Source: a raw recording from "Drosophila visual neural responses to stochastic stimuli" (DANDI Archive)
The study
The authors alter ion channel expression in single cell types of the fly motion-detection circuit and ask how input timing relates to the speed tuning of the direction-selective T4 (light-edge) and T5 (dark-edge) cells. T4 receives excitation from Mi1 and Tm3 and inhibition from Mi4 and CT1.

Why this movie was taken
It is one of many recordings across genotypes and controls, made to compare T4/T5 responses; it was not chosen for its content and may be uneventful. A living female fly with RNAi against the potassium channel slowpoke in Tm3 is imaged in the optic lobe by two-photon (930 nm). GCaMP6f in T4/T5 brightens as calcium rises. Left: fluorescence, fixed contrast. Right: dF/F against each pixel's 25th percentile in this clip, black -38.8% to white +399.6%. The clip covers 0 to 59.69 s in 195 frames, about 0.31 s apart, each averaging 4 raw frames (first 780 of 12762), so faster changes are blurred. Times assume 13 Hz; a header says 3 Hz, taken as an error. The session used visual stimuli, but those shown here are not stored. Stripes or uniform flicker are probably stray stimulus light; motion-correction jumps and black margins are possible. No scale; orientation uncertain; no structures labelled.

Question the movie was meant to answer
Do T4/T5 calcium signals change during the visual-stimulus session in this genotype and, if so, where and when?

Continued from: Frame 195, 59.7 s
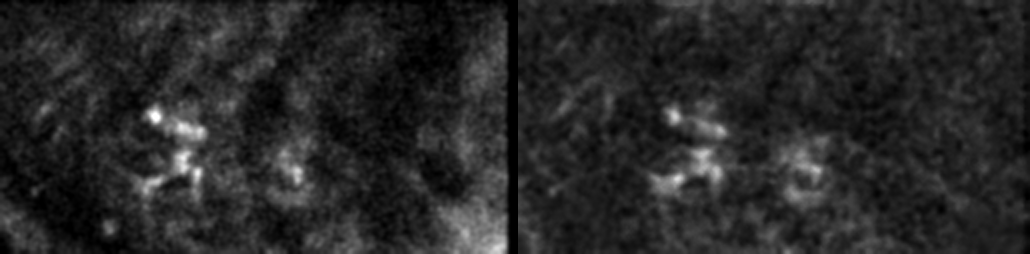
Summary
T4 and T5 neurons compare differently timed inputs to detect moving light and dark edges. Excitation opens calcium channels, GCaMP6f reports the calcium rise, and signal falls as calcium clears. Here most labelled processes rested near baseline, with brief responses. Five ordered waves crossed the arbors, each taking about two seconds where seen whole: inward from the lower limit of the field at 11–13 s and, weakly, at 23–25 s; the opposite way at 33–35 s and 45–47 s; and inward again from 58.8 s, still active at 59.7 s. Sites behind each front recovered in place. A strip across the dark gap rose along its length near 8, 32 and 56 s, and one upper process stayed active from about 20 to 24 s. The waves probably reflect edges crossing the retinotopic map. The parallel neurites came and went near these responses, lighting in opposite orders at 13 s and 33 s as the waves did, so calcium is likely, with some contribution from movement or focus.

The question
This movie answers the question partly. T4/T5 calcium signals do change, mainly along both borders of the dark gap and in the strip beyond it. The clearest evidence is the four stronger waves, at 11.1–13.2 s, 32.6–34.8 s, 44.9–47.1 s and 58.8–59.7 s. Individual sites rise and fade in place, which movement alone cannot easily explain. By contrast, 3–6 s, 40.6 s and 53.5–54.8 s show near-rest. Stimulus records are missing, but five other flies of this dataset, including two genetic controls, show waves of the same order and direction within about a second of the same times, so visual drive is very probable. Since controls show them too, the waves themselves are not an effect of slowpoke RNAi in Tm3; whether the RNAi alters their strength or timing cannot be judged from one clip per fly.

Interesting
1. Waves travelled in opposite directions. On the far border the waves at 11, 33 and 59 s lit closely similar sites despite their directions, whereas on the near border beside the gap the 11 and 33 s waves lit different ones. Some processes may respond to both directions while neighbouring ones prefer one, as expected if terminals of opposite preference lie in adjacent lobula plate layers (PMC6338461). I am confident of the order, less of its basis. Known moving edges, with single-process direction tuning, would test this.

2. Background light in the darkest tissue rose around the waves at 11, 33 and 59 s and fell around those at 23 and 46 s, here and in other flies. If this is stray screen light, light edges alternated with dark edges, so T4 and then T5 may dominate. On the far border the two presumed dark waves also resembled each other more than the light ones. Confidence is moderate; separate T4 and T5 drivers with stored stimuli would decide.

3. One upper process stayed bright for seconds (20.3–23.4 s), and a rounded profile in the corner mass for longer (33–47 s), whereas wave sites faded within about half a second. Prolonged drive or slow clearance is possible; confidence is moderate. Repeating slow and fast stimuli with faster imaging, in RNAi flies and controls, would show whether duration depends on stimulus or genotype.

